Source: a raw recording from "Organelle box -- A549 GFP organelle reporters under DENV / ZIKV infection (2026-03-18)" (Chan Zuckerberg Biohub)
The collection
Live A549 human lung adenocarcinoma cells, each well carrying one GFP-tagged organelle marker, were imaged in 3D every 6 hours on a spinning-disk confocal under Dengue virus infection, Zika virus infection or no infection (two control wells), giving organelle time courses under each condition.

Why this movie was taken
It is one field of uninfected control well B6, one of 18 control fields with this marker. Left panel: GFP-tagged RAB11A, a marker for recycling endosomes, as a maximum projection that may not span the cells' whole depth, reduced in size, gamma 0.7, fixed contrast; the brightest parts can saturate. Right panel: label-free phase of the same field, one plane, reconstructed from brightfield. Scale 0.353 µm per pixel. There are only 4 frames, at 0, 6, 12 and 18 h after the first; filming began a few hours after virus was added to the infected wells. Cells can move, divide or detach unseen between frames. Bleaching, drift and focus are uncorrected. Machine-predicted nucleus and membrane channels are not shown. Fields of one well may overlap and are not independent replicates.

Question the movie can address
Without added virus, what do the RAB11A signal, cell shape and cell number do over 18 h, if anything?

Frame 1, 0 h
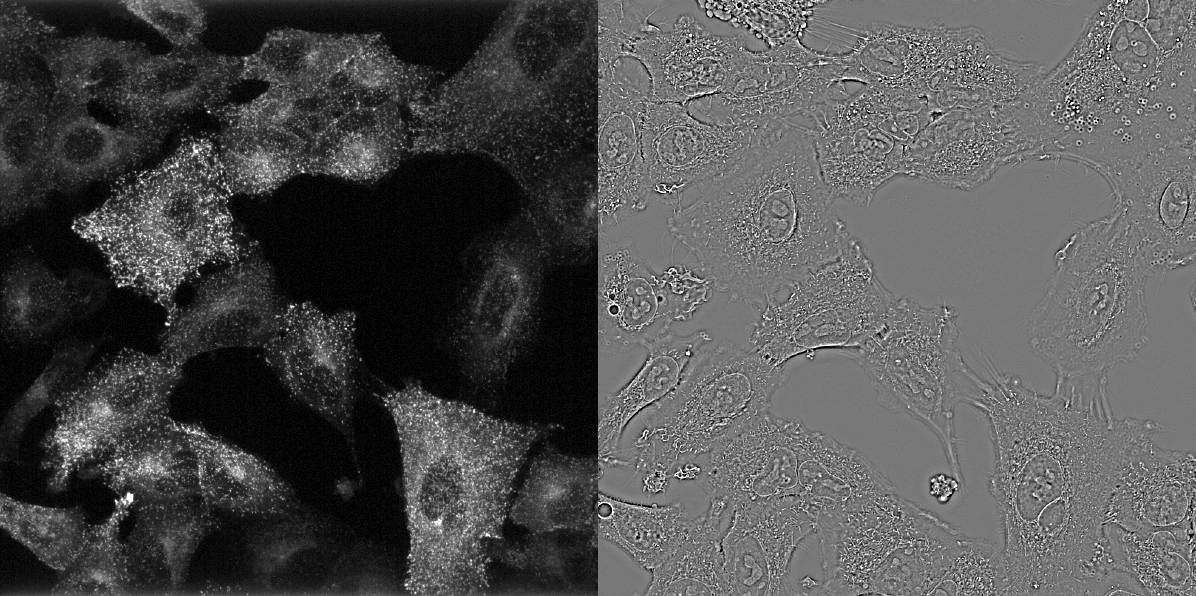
These A549 lung carcinoma cells keep returning internalised membrane and receptors to their surface, and GFP-RAB11A marks part of that route. In other cells, RAB11A, a small GTPase, sits in its GTP-bound form on recycling endosomes and recruits effectors, including FIP proteins and myosin V. Carriers travel along microtubules between a compartment near the centrosome and the periphery, supplying membrane for exocytosis, migration and division. Without added virus, this field shows how much the marker, cell shape and cell number vary on their own; frames six hours apart cannot follow individual carriers.

At the start the cells are mostly well spread and adherent, joined in patches around open substrate (about 18% of the field), with intact nuclei and nucleoli in phase. RAB11A forms fine puncta through the cytoplasm and is sparse over nuclei. Several cells also gather it into a brighter patch beside the nucleus, probably the pericentrosomal recycling compartment, while the brightest cell carries dense puncta out to its margins. Neighbours differ about five-fold in signal, probably from unequal tagged-protein levels, though cell thickness and projection depth may contribute. One tapered cell trails a thin process, suggesting migration or incomplete retraction, and a bright cell at the top edge has drawn in behind a beaded margin and long retraction fibres. Loose granular clumps suggest some dead cells or debris. A very large cell at the upper right holds at least three nuclei pressed together and many vacuole- or droplet-like bodies, so uninfected does not mean uniform.

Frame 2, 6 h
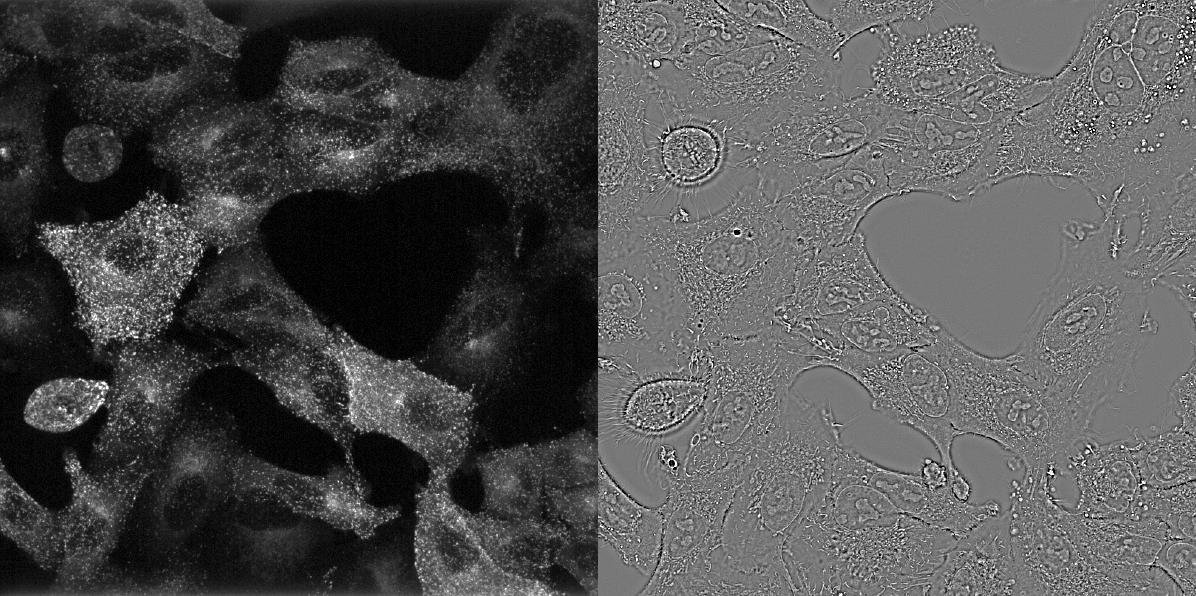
Uninfected cells keep migrating and remodelling their contacts, and bare substrate falls from about 18% to 11% of the field. The tapered cell, if followed correctly, still has its tail but now lies between neighbours, and a bright RAB11A cell joins the bridge across the open substrate. The gaps have smooth, concave margins, probably actomyosin-rich edges pulled taut between adhesions.

Two cells at the left are now rounded and ringed by fine radial fibres, probably retraction fibres left as they drew in. Such fibres also form when interphase cells detach (PMC10165398), but here neither cell shows a nuclear outline, and the rounder one has a coarse bar across its centre where RAB11A is weakest, probably condensed chromosomes. Mitosis is therefore likely, more firmly for the rounder cell, without a chromosome marker to confirm it. The rounder one carries modest, still punctate RAB11A on either side of the bar; the oval one is bright throughout and brightest at its pointed end, partly because rounding stacks more cytoplasm into the projection.

The brightest spread cell has shifted but keeps dense puncta out to its margins, so its high marker level persists. The large bright cell at lower right is gone. The bridge cell and a cell at the lower edge, joined by a narrow RAB11A-bearing neck, match its brightness and fine texture and could be its daughters; a third cell there is only half as bright. Division or migration went unseen.

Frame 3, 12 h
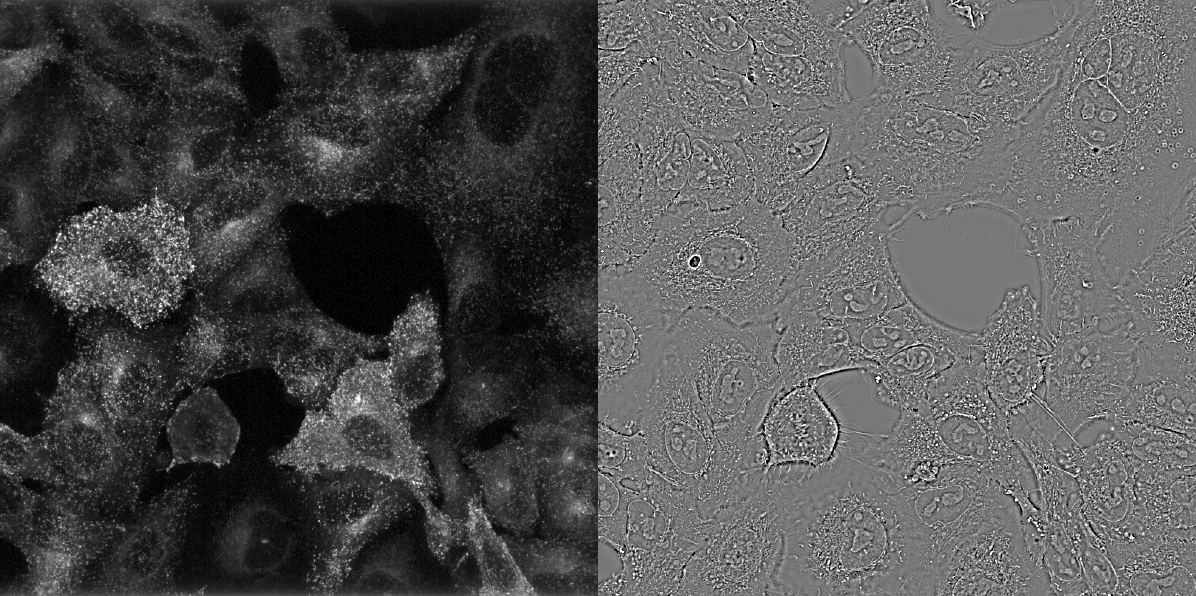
The uninfected sheet is filling in as cells spread and probably divide: both central gaps have shrunk, bare substrate is down to about 4% of the field, and the upper left is more crowded with nuclei. Neither rounded cell remains at the left. Two nuclei pressed side by side near the upper one's former site, each with dim RAB11A around it, could belong to its daughters, which would support mitosis, but the bright oval cell has no clear successor and may have divided, respread or detached.

Another cell beside the lower gap is now compact and polygonal, anchored by corners and long fibres across bare substrate. It shows no nuclear outline, and a narrow band of coarse material crosses its centre where RAB11A falls to about half, so it is probably at or near metaphase while still held by its adhesions. Its RAB11A persists as many fine, faint puncta over a haze, somewhat brighter at the edge and with no juxtanuclear patch, suggesting endosomes scattered through the cytoplasm rather than lost.

The bright bridge cell is now one of two adjacent bright cells, the other pushing into the large gap. That second cell is dimmer and more sharply punctate and trails long fibres toward the lower right, so it may be a neighbour that moved in rather than a sister. The brightest cell keeps dense puncta despite a rounder outline, so shape change alone does not disperse this pattern.

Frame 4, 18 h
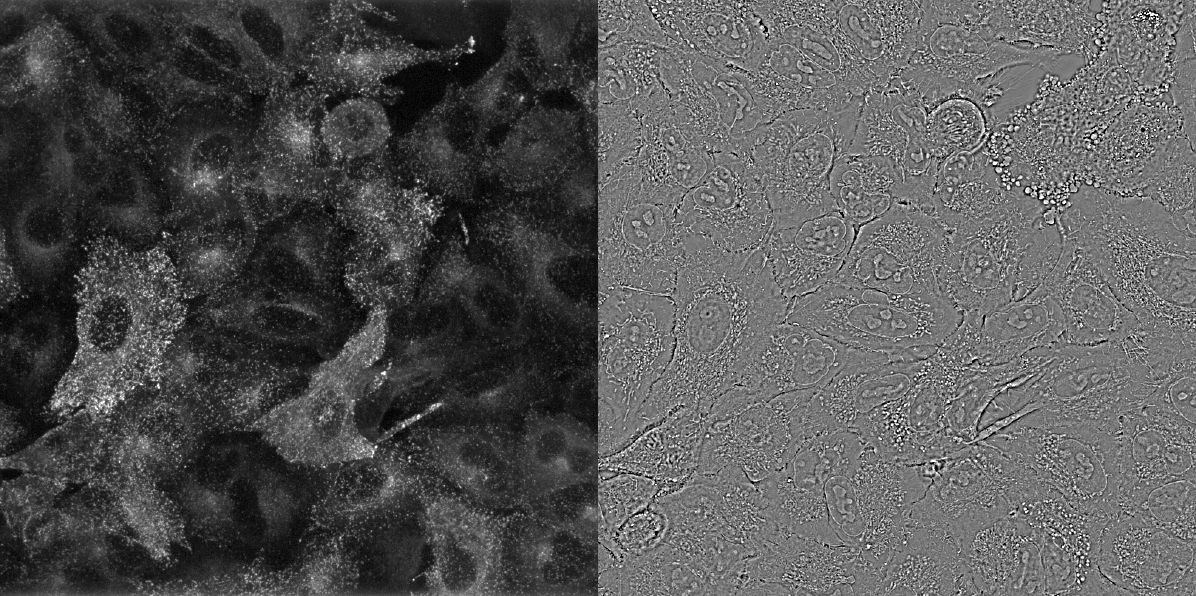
The uninfected cells have now closed both central gaps by migrating, spreading and probably dividing, since nuclei occupy ground that was bare at 12 h and only about 1% of the field stays open. Of the two adjacent bright cells, the finer-textured bridge cell is stretched across the ground between the former gaps, and the more punctate bright cell farther up is probably the other; if so, each has kept its own signal level and texture. A thick RAB11A-bearing strand beside the stretched cell is probably a retracting tail.

The compact polygonal cell is gone. A close pair of dim nuclei near its site could be in its daughters, but a dim neighbour was already there, so its fate is unresolved. A newly rounded cell near the top has no clear nuclear outline and holds coarse curved strands where RAB11A is low, so it is probably in mitosis; its RAB11A is hazy with weak puncta.

At upper right, where the large multinucleate cell lay, cells have contracted behind a margin of round, phase-bright bodies, next to a small patch of newly exposed substrate, and the three nuclei can no longer be made out. A similar beaded edge appeared on a cell at the top at 6 h, and that area was spread again by 12 h, so retraction and blebbing are as plausible as lasting stress or lipid accumulation. The bodies carry no matching bright RAB11A.

The brightest cell has elongated yet keeps dense puncta. Across 18 h, crowding and shape change substantially without added virus, while RAB11A remains mostly punctate and uneven between cells.

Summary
A549 cells recycle internalised membrane to their surface; in other cells, RAB11A organises this route from recycling endosomes near the centrosome and along microtubules. Here GFP-RAB11A marks puncta throughout the cytoplasm and, in some cells, a juxtanuclear patch that is probably the pericentrosomal compartment.

At 0 h, spread cells formed patches around bare substrate, about 18% of the field. By 6 h, cells had bridged it, leaving smooth, concave-edged gaps (11%), and two cells had rounded on radial fibres; one or both were probably mitotic. By 12 h, both gaps had shrunk (4%), nuclei were more crowded, and another compact cell had a central band resembling a metaphase plate. By 18 h, the central gaps were closed and about 1% stayed open, probably by migration, spreading and division together, although no cytokinesis was caught. Another cell had rounded, probably for mitosis, while cells at upper right had contracted behind a beaded margin and exposed a little substrate. Puncta persisted throughout, and the brightest cell kept its dense pattern as its outline changed.

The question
The movie answers this partly. Cell shape clearly changes without added virus: cells spread and elongate, and some round up (6, 12 and 18 h). Cell number in the field rises: a rough count by eye from the phase image goes from about 30 to about 50, uncertain by several cells. That is a doubling in about a day, close to the 22 h reported for A549 (PMC1368995), and probable mitotic cells are present, so division could supply most of it, though immigration cannot be excluded. RAB11A stays mostly punctate and uneven between cells in all four frames, with no field-wide collapse or clustering. Mean signal over cell-covered ground shows no steady trend and varies by about 13%, within the spread of two other control fields; the brightest regions dim by about a fifth in all three fields, which bleaching, focus, cell thickness or dilution by division could explain. One field also cannot represent the well, or show which changes would be virus-specific.

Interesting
1. Probable mitotic cells keep RAB11A puncta but lack the juxtanuclear patch: puncta flank a central bar at 6 h, are fine and slightly edge-rich at 12 h, and are weak over a haze at 18 h. In HeLa cells, the RAB11 effector FIP3 is cytosolic in metaphase and returns to membranes later (PMC3310825), while recycling endosomes have been reported to carry centrosome proteins in metaphase (cited in PMC8933627). Endosomes may scatter or regroup as mitosis advances. Low confidence, because rounding thickens the projection and stages are read from phase. Test with a chromosome dye, z-stacks every few minutes and endogenous RAB11A staining.

2. The brightest cell keeps dense puncta out to its margins for 18 h, without an obvious dominant juxtanuclear patch. High marker level may shift endosomes outward, or this may be a stable cell state, perhaps with stronger tethering: in HeLa cells, excess myosin Vb holds RAB11A-positive endosomes at the periphery (PMC2533098). Level alone may not suffice, since the similarly bright bridge cell is finer-textured. Persistence is fairly certain if the cell is tracked correctly; the cause is not. Test by titrating expression, comparing with an endogenous tag, and measuring transferrin recycling.

3. The large upper-right cell, rich in round bodies, holds at least three closely pressed nuclei from 0 to 12 h, so it is probably multinucleate, perhaps after failed cytokinesis or fusion. It lies where contracted, beaded cells appear by 18 h. Multinucleation is fairly certain; later stress or death is low confidence, since similar beading at 6 h did not last. Test with DNA, membrane, lipid-droplet and viability dyes.

